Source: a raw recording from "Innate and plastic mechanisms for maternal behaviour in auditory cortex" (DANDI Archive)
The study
The authors image calcium in excitatory or inhibitory neurons of the auditory cortex of female mice while playing pure tones, pup distress calls, or calls altered in tempo or pitch. They ask how much cortical sensitivity to pup calls is innate, and how experience with pups and oxytocin shape it.

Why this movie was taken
This C57BL/6 virgin female was co-housed with a mother and litter, tested for pup retrieval every 12 hours, and imaged at baseline, first retrieval, 24 hours later and 6 days after retrieval. This recording is from the first-retrieval stage, with pure tones in half-octave steps; sound times are not stored. In vivo two-photon imaging of a calcium indicator (type not recorded) in excitatory neurons; a cell brightens as calcium rises with firing. One grey panel, 232 frames at about 3.9 per second (0 to 59.14 s), excerpted from raw frames 730-963 of 1450. A running mean of 3 frames (0.8 s) and slight smoothing blur fast events; contrast is fixed, gamma 0.7. Motion and bleaching are not corrected. Scale not recorded; the view may be rotated or mirrored.

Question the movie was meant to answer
Which cells, if any, change brightness during the tone session, when and for how long, and do they change together or separately?

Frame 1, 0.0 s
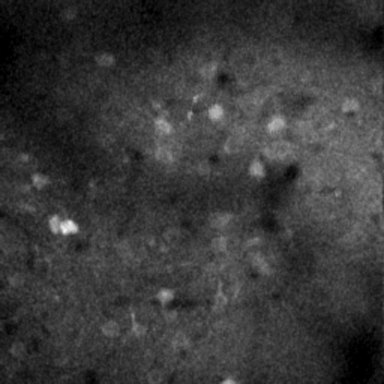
The excitatory neurons here sit in a thin optical slice of auditory cortex, probably layer 2/3, embedded in neuropil whose mingled axons and dendrites give the diffuse glow. Spikes open voltage-gated calcium channels, calcium binds the indicator, and the soma brightens, then fades over a second or so as pumps and exchangers clear the ion. In auditory cortex generally, tones arrive through the thalamus, each neuron prefers certain frequencies, and inhibition keeps firing sparse, so half-octave tones should recruit different small subsets. The recording samples that tuning around this virgin's first pup retrieval, when experience and oxytocin may be reshaping inhibition and excitation.

At this moment the visible population is mostly dim. Two abutting somata stand out, one much the brighter of the pair, while perhaps eight scattered cells glow moderately and many others barely rise above the neuropil. A few somata show a short stretch of process, probably dendrite, lying in the plane. The unlabelled dark gaps are probably blood vessels or their shadows. One frame cannot separate recent firing from strong indicator expression or chronically high calcium, so the bright pair are only candidates for activity: a fall in their signal would support firing, whereas steady brightness would favour baseline differences.

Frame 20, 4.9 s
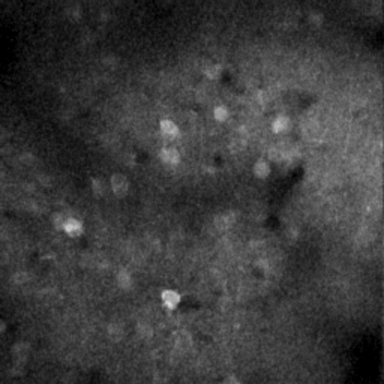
A small group of neurons fires in a brief burst, then a few others take over, while most of the population stays quiet. At 0.8 s the upper soma of a stacked pair brightens sharply, and a pyramidal-looking cell lights up in its proximal dendrite more than in its soma, along with scattered process fragments. Both cells fade by about 2.6 s, as expected when calcium is cleared. Thin dendrites have little volume per membrane channel, so back-propagating spikes or local dendritic spikes could explain the strong dendritic signal. At 2.6 s another neuron shows a long dendrite and a side branch, so activation is staggered. The abutting pair dims gradually to 3.3 s, favouring earlier firing over fixed expression differences.

By 4.9 s a different soma is strongly bright, possibly from firing, but the tissue has shifted sideways and probably in depth: dendrites vanish together and other ring-shaped somata appear. That last gain is therefore uncertain. Without sound times, none of these responses can be assigned to a tone.

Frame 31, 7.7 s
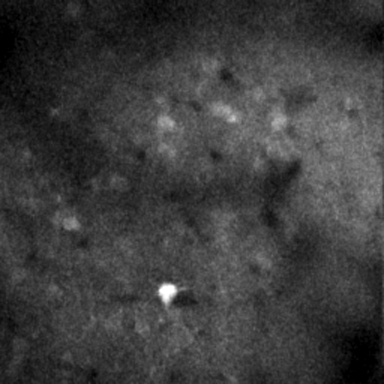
One excitatory neuron fires hard while its neighbours stay quiet, so this looks like a private burst rather than a network event. The soma already bright at 4.9 s jumps to display saturation by 5.4 s, and a forked dendrite lights up with it. No other soma gains comparably, so the earlier rise, which I called uncertain, probably was the onset of firing. Back-propagating spikes probably carried calcium entry into the dendrite, which fades by 6.7 s while the soma stays bright. Thin processes clear calcium faster because of their high surface-to-volume ratio, though drift out of the plane could contribute.

The soma eases slightly around 6.1–7.2 s, then looks fuller at 7.7 s, suggesting renewed or continuing spikes rather than one simple decay, but saturation hides the true amplitude. Most other somata blur and dim together as the tissue shifts, so their loss need not mean less firing. A bright patch beside one upper soma at 7.7 s could be a newly active neighbour or one moved into focus.

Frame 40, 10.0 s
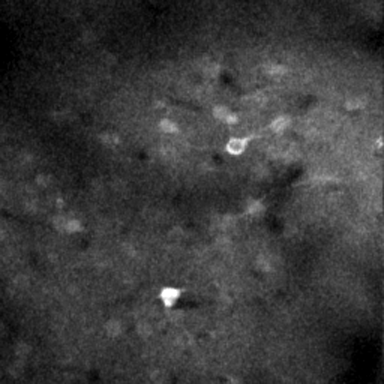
A second set of excitatory neurons now fires while the first burster stays loaded with calcium. Between 8.7 and 9.2 s a previously invisible soma appears as a ring, then brightens through 9.7 s and remains bright at 10.0 s, with a dendrite running toward a neighbouring cell. The ring fits indicator filling the cytoplasm but largely excluded from the nucleus. Nearby cells and vessel gaps were similarly sharp at 8.2 s without this soma, so firing is likelier than a focus shift alone.

A dimmer soma beside the branched vessel rises over the same second, and a long process beyond the vessel lights up around 9.2 s, so a small scattered group is roughly co-active. A shared tone or local input could explain this. The patch beside the upper soma peaks near 8.2 s and fades, suggesting a separate brief response.

The saturated soma has outlasted a single short transient, suggesting sustained firing or poor calcium clearance; its doubled outline at 8.4 s is motion.

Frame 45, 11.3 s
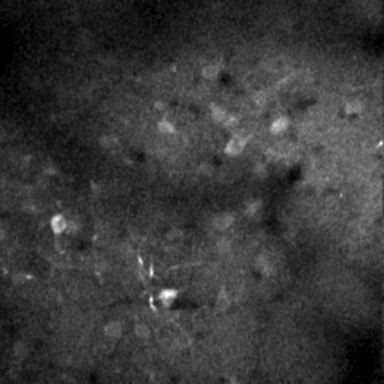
Activity passes to dendrites and another soma as the two earlier bursters clear calcium. Several thin process segments beside the long-loaded soma emerge at about 10.2 s, strengthen to 11.0 s and persist at 11.3 s. That soma is meanwhile falling from saturation, so they more likely belong to one or more neurons whose somata lie outside this slice. Back-propagating spikes or local dendritic spikes could load them. A slight focus shift may have helped reveal them, but nearby somata and the vessel gap hold steady as they brighten.

The ring-shaped neuron fades steadily, its dendrite dimming before its soma, repeating the faster clearance in thin processes. In the paired somata across the field, the formerly dimmer cell rises gradually, then jumps at 11.3 s with a short process below it while its partner stays dim. This probably marks a new burst, again in one neuron rather than its neighbourhood. The staggered onsets argue against a single synchronous population response.

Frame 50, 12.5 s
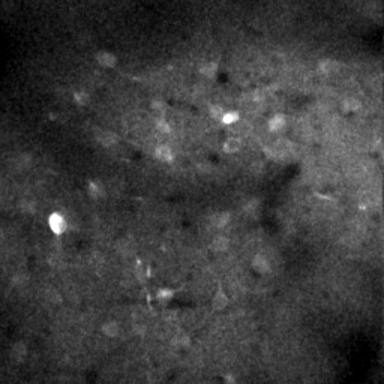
The paired-soma burst grows into a strong, sustained event, and a small cell in the upper cluster fires about a second later. The first soma climbs from 11.3 s to saturation by 12.0 s and stays there, while its abutting partner remains dim. Its branching process becomes visible farther from the soma at 11.8–12.0 s, then fades by 12.5 s; probably back-propagating spikes loaded the dendrite, which clears faster than the soma, although drift could contribute. The pale ring fills in, but saturation could hide a nucleus that still excludes indicator. In the upper cluster, the cell that saturates by 12.5 s is the same patch that brightened near 8.2 s and more weakly near 10.5 s, so this is its third and largest response, and its touching neighbour again does not follow. The lower soma of the stacked pair also about doubles between 11.5 and 12.3 s, so the burster has at least two companions within about a second.

The earlier long-loaded soma keeps clearing calcium. The dendrite segments beside it nearly vanish by 12.3 s and return at 12.5 s, so focus movement probably dominates that dip. Several dim somata and processes appearing together near the upper edge around 12.0 s may likewise reflect a depth shift.

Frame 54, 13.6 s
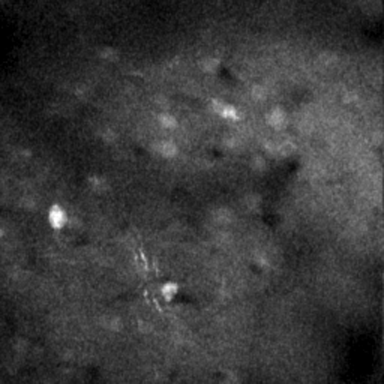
The two recent bursters begin to ease, though the tissue moves in depth again, so only part of this is physiology. The upper-cluster neuron leaves saturation within about a second, consistent with a short burst followed by calcium clearance, but its outline smears at the same time, which would also lower its peak. The paired-soma burster stays very bright, dimming only slightly by 13.6 s as the process below it fades. It has probably fired longer or taken in more calcium.

The long-loaded soma brightens again from about 13.3 s. Renewed spiking is possible, but a ring-shaped soma, a small pyramidal cell and the process beyond the vessel disappear over the same interval, so movement through the soma's brighter middle could explain the gain. The dendrite segments beside it become several near-parallel strands, probably partly the same branches doubled by averaging during motion rather than newly active dendrites. No neuron clearly starts a new burst.

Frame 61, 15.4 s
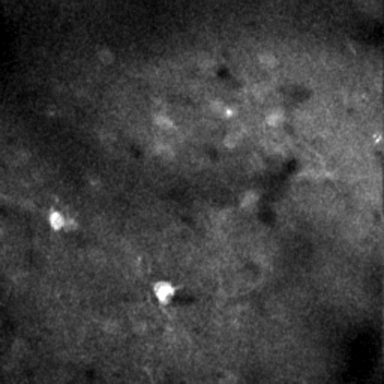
The long-loaded neuron probably fires again: its soma keeps climbing from 13.8 s, saturates over part of its area by 14.8 s and over most of it by 15.4 s, with a short process visible beside it. A continued rise over more than a second strengthens the renewed-spiking reading I left open, although tissue movement still contributes. The nearby dendrite strands fade almost entirely by 14.8 s while this soma brightens, which fits their belonging to other neurons, but they could also have left the plane.

The paired-soma burster dims to about 14.1–14.3 s, then partly saturates again at 14.8 s just as its abutting partner appears as a whole, sharp-edged cell. That partner is already fading at 15.4 s. A brief shared response is possible, but a return to their focal plane would brighten both at once. The upper-cluster neuron shrinks to a small bright spot, from clearance, movement or both. A process beyond the vessel and spots at the field edge emerge from 14.8 s; activity and refocusing cannot be separated there.

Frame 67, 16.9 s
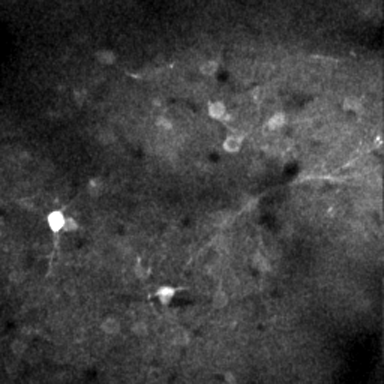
The paired-soma burster takes on a fresh calcium load, and a small group of other excitatory neurons lights up with it, while the tissue moves to another depth around 16.1 s. The burster had eased to partial saturation at 15.4–15.6 s; by 16.1 s its whole soma saturates and its descending dendrite reappears, while its abutting partner stays much dimmer. The vessel gap contracts from a branched profile to separate round ones and processes sharpen across the field, so some of the gain is refocusing. However, this plane resembles that of 12.5–12.8 s, when the burster was less fully saturated and the long-loaded soma about half as bright as at 16.4 s. Both therefore probably admitted more calcium since. The long-loaded soma's change to a smaller body with two processes reflects a different slice.

From 16.4 s the view is steadier, yet the ring-shaped neuron, its upper neighbour and the long process crossing the vessel keep brightening to 16.9 s, suggesting calcium entry in a few neurons together. The ring neuron and process also appeared together near 9.2 s; they may share input. The present plane is no closer to that one than to many others, so a simple return of focus is an unlikely explanation.

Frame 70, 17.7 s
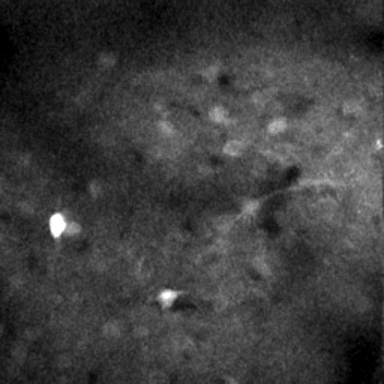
No neuron clearly starts a new burst; the paired-soma burster stays heavily loaded with calcium while the tissue slides to another depth. Its soma remains saturated throughout and its partner stays dim, so continued spiking or slow clearance in that one cell still fits. Its descending dendrite is mostly gone by 17.4 s, but thin processes across the field vanish with it and the vessel profiles lengthen and merge, so focus explains this better than rapid calcium clearance. The ring-shaped neuron, its upper neighbour and the long-loaded soma also soften or dim, and their apparent decline cannot be read as the end of firing.

The same interval reveals useful anatomy: from 17.2 s a soma brightens beside the vessel, and by 17.7 s it looks continuous with the long process crossing it. The shift may simply uncover this soma, but its process had already been gaining at 16.9 s, so calcium entry could contribute. The soma and process I counted separately at 10.0 s may therefore be one neuron, making that co-active group smaller than I suggested.

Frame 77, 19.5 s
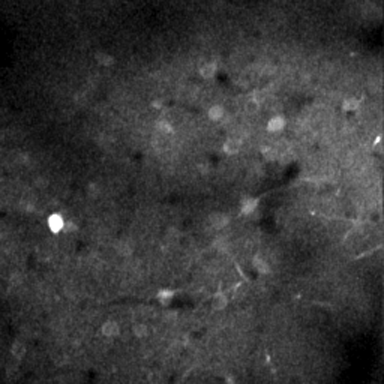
The long-loaded neuron seems to be clearing calcium again, while the paired-soma burster stays saturated without a visible break. The long-loaded soma loses brightness gradually through 19.5 s, and it is dimmer at 19.2–19.5 s than at 17.9 s even though nearby structure is sharp at both times. Clearance is therefore likely, though a different slice through the cell could contribute. The paired burster's bright area becomes rounder as its dendrite stub leaves the slice. With some seven seconds spent mostly at saturation, either repeated spiking or impaired calcium handling could be responsible. The soma beside the large vessel also stays bright, still joined to its process where that crosses the vessel, although the stretch beyond the vessel fades.

Thin processes newly light up from 18.9 s, first one beyond the large vessel, then by 19.2 s several segments around a small vessel and near the field edge, with no soma bursting alongside them. Calcium entry into dendrites whose somata lie outside the slice would explain this. Faint ring-shaped somata sharpen over the same interval, so a new depth may also have helped expose them.

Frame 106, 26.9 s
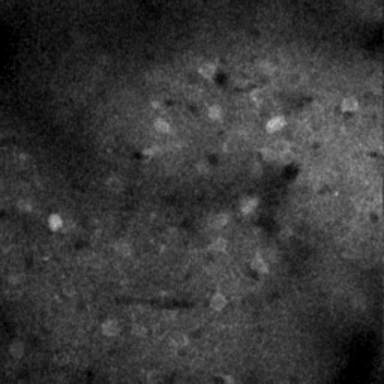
The two heavily loaded neurons now recover from their bursts while most of the population stays quiet. The paired-soma burster leaves saturation between about 20.5 and 22 s, then dims to a moderate glow by 26.9 s. Several unrelated somata hold nearly the same brightness, so its decline is probably true calcium clearance. The fall takes many seconds, much longer than a brief transient usually does, so firing probably tapered rather than stopped abruptly, or a large calcium load is clearing slowly through pumps, exchangers and buffers.

The soma beside the large vessel holds a steady elevated glow throughout, about three times its level at the start of the recording, so a third neuron remains loaded. One soma of the upper cluster gives a small, brief response, gaining about a fifth to a quarter near 23.6 s and settling by about 26 s.

The soma against the narrow vessel, probably the long-loaded cell, fades sooner: it becomes a dim ring by 22.0 s and barely shows after 23.0 s. The vessel's changing profile means some of that loss could be depth. The dendritic segments lit at 19.5 s are dark by 22.3 s, when the tissue is at nearly the same depth, so they were brief calcium transients.

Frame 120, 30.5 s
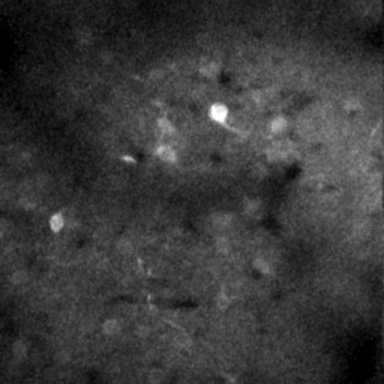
The quiet spell ends as a few excitatory neurons fire in sequence, led by one strong burst. The first sign is a compact spot with a short process, perhaps a dendrite or the edge of a cell, which lights by 28.2 s, peaks near 28.7 s and is almost gone by 30.0 s, like a single brief transient. Thin processes near the field edge follow at 28.7–29.2 s.

A soma of the upper cluster that was dim but already in focus, the one that stayed quiet while its touching neighbour burst at 12.5 s, then becomes a bright ring by 30.0 s and saturates by 30.5 s. Its dendrite is faintly visible at 29.2 s, before the soma gains; calcium rises readily in such a small volume, though a depth change could also have exposed it. The lower soma of the stacked pair and a process fragment across a small vessel brighten together by 30.0 s, possibly one neuron or shared input. At 30.5 s the paired-soma burster starts to rise again, and process segments beside the narrow vessel light with it along the branches seen at 11.3 s. Other somata soften, but those branches were dark at a similar depth around 21–22 s, so calcium entry is likelier than refocusing.

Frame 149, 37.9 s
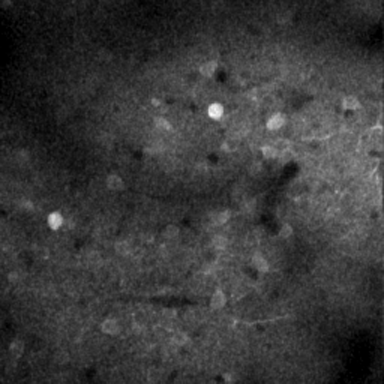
The coactive episode peaks about half a second later, then the somata unload calcium slowly. The neuron with a dim abutting partner, probably the earlier paired-soma burster, fires again: it goes from moderate at 30.2 s to saturation by 31.2 s, with thin processes lit above and below it. The soma already saturated at 30.5 s stays loaded, so their responses overlap but start at different times. Separate process fragments, beside that soma and crossing the lower vessel, also flare at 31–32 s. All are nearly gone by 33.0 s, probably brief dendritic or axonal calcium entry, though drift may hasten their loss. As they fade, the ring-shaped neuron of 9–10 s lights again at 32.3–33 s with the same dendrite, so it joins late, more weakly than before.

The repeat burster dims gradually from 33.0 s yet remains well above baseline at 37.9 s. The other bright soma loses its dendrite by about 34.3 s, dips as the tissue blurs near 35 s, then saturates again at 36.1–36.6 s. That rebound exceeds its brightness before the dip while a neighbouring soma hardly changes, so a few more spikes are likelier than refocusing alone. Faint ring somata and a new thin process at 37.9 s sharpen together, so a depth shift is likelier than new firing.

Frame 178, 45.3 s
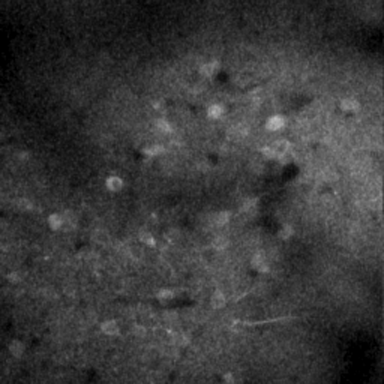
The two loaded neurons finish clearing calcium while one soma at the edge of the large vessel fires a brief, private burst. That vessel-edge soma begins to rise about 37.9 s, peaks near saturation at 38.7 s, is much dimmer by 40.5 s, and is close to its starting level by 42.8 s. Its abutting neighbour does not follow, and surrounding somata hold steady, so a short spike burst explains this better than focus. A fine process at the vessel's edge brightens and fades with it, perhaps by shared input. The compact spot that flashed at 28.7 s flashes again near 41 s. Both loaded somata decline gradually to a moderate glow by 45.3 s while a nearby soma holds or gains, which supports true clearance.

Long processes and many bright points appear across the field at 44.0 s and are largely gone by 45.3 s. The tissue softens at 42.8 s, yet by 44 s it lies at much the same depth as at 25 and 37 s, when these processes were dark, so a brief wave of dendritic or axonal calcium entry is likely. A ring-shaped soma also emerges at 44.0 s and is brighter at 45.3 s, well above its level at that depth near 37.6 s, so it has probably begun firing.

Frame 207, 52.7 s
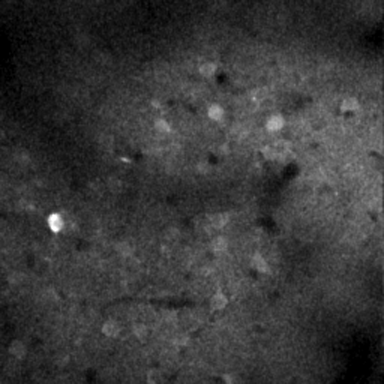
The neuron with a dim abutting partner fires another strong burst after first clearing its previous calcium load. It falls close to its partner's brightness by 49.2 s, although blur contributes there, then goes from moderate at 50.2 s to saturation at 51.5 s, with processes lit above and below. By 52.7 s the processes have vanished while the soma stays very bright. Its partner stays dim and other somata hold steady, so refocusing cannot explain the rise. If this is the same cell throughout, its major onsets near 11, 31 and 51 s are about 20 s apart. A recurring preferred tone could explain that, but so could chance or internal network state.

It is not wholly alone. Beaded segments at 50.2 s retrace the narrow-vessel branches lit at 11.3 and 31 s, and fade as the burster begins to rise, so they probably belong to another neuron or axon rather than to its dendrite. The process fragment beside the small vessel, lit at 30.0 s, brightens again and peaks near 52.0 s, but the upper-cluster soma does not join this time. The ring-shaped soma fades steadily from 45.3 to 47.9 s while neighbours hold, consistent with a transient clearing; the compact spot flashes once more near 46 s.

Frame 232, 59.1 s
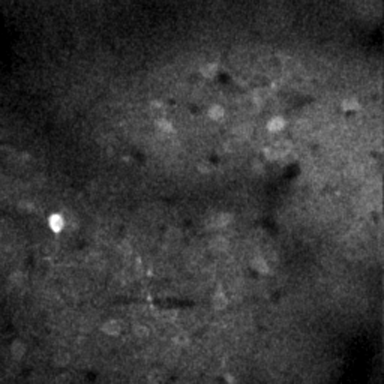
The repeat burster clears part of its calcium load and then fires again, while another neuron gives one brief, separate response. The burster falls from saturation at 52.7 s to moderately bright by 58.1 s, then saturates at 59.1 s with a faint process below it. It is much brighter than at 57.1 s, when the tissue was comparably sharp, and other somata hold steady, so renewed spiking is likelier than refocusing. This onset, only about 7 s after the last, weakens the 20 s recurrence I suggested.

The ring-shaped soma between the burster and the upper cluster, last lit at 44–47 s, appears again by 53.3–53.8 s and fades over two to three seconds. That fits a second short transient in the same cell, though the dim partner sharpens as it appears, so depth may contribute.

Process fragments at 54.8 s give way to a branched dendrite and distant strands at 55.8 s, nearly all gone by 57.1 s. The branched dendrite is the one seen at 2.6 s, at a similar depth, so calcium entry and refocusing cannot be separated there. The narrow-vessel branches brighten from 58.4 s, in step with the burster, as they did near 31 s; they were dark at similar depths, which favours a real, shared event. The excerpt ends as it ran: sparse, staggered firing, with a few elements recurring together but no population-wide synchrony.

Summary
Excitatory neurons of auditory cortex fire here in sparse, staggered bursts. Spikes admit calcium, somata brighten and clearance restores them; dendrites often fade sooner. After brief responses at 0.8–2.6 s, one soma beside a narrow vessel loads heavily from about 5 s, dips near 12 s, reloads by 15–16 s and recovers after 19 s, though a depth change probably exaggerates its disappearance. A ring-shaped neuron brightens near 9 s and more weakly near 17 and 32 s. A small upper-cluster cell responds near 8, 10.5 and 12.5 s. The paired-soma burster starts near 11 s, eases at 13–15 s, stays saturated from 16 to 20 s, and clears slowly by 27 s; a soma beside the large vessel also stays elevated from about 17 to 28 s. After a quiet spell, the upper-cluster cell's touching neighbour saturates by 30.5 s and the burster again by 31.2 s; both decline by 45 s. A soma at the large vessel's edge responds briefly, peaking at 38.7 s, and a second ring-shaped soma near 45 and 53.5 s. The burster rises again near 51 and 58.4 s, while its partner stays dim. Most of the population never responds clearly. In awake rat auditory cortex, sounds typically drive fewer than 5% of neurons strongly at any instant (PMC2214813); inhibition may contribute, but was not observed here.

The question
Partly answered. A few neurons change strongly, mostly separately. The burster is the clearest: moderate at 0.0 s, bright at 11.3 s, saturated at 16.9 s, moderate until 30.2 s, saturated at 31.2 s, and bright again at 51.7 and 59.1 s. Its high-calcium periods last many seconds. The upper-cluster neighbour is saturated at 30.5 s but moderate at 0.0 and 59.1 s; its response overlaps the burster's, starts about half a second earlier, and is not repeated at the burster's other onsets. The vessel-edge response at 38.7 s lasts only a few seconds. Small groups do coactivate, near 11–12, 30–32, 50–52 and 58–59 s, but no population-wide burst appears. Depth shifts, largest between about 4 and 18 s, make dendrites and dim somata less reliable, saturation hides amplitude, and missing sound times prevent any assignment to tones.

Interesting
1. Touching neurons behave independently. The burster's partner starts brighter and loses its calcium over the first seconds; afterwards the burster dominates. In the upper cluster, one cell fires at 12.5 s without its neighbour, and the neighbour fires at 30.5 s without it. This could mean different tuning or excitability. I am fairly confident of the independence, not of its cause. Motion-corrected traces aligned to tones would test it.

2. The burster holds calcium for many seconds, far longer than a usual brief transient, although the brightest cells in recordings from another retrieval-stage mouse and from this mouse at baseline also stay high for roughly 5–10 s. Repeated spiking, slow clearance or indicator buffering could explain this; the long duration is clear, the cause is not. Targeted electrical recording during imaging, with indicator expression measured, would separate them.

3. Process segments beside and across the narrow vessel recur near burster onsets, at 11.3, 31.0, 50.2 and 58.9 s. After 20 s they light only at these times, from about 1.5 s before the burster's rise to in step with it, and they are dark at other times when the tissue lies at a similar depth. Refocusing alone is therefore unlikely. At 50.2 s they fade before the burster rises, so they probably belong to another neuron or an axon sharing its input. My confidence in the recurrence is moderate, since it rests on four onsets. Fast volumetric imaging could trace the processes and test whether they predict the burster across many more onsets.

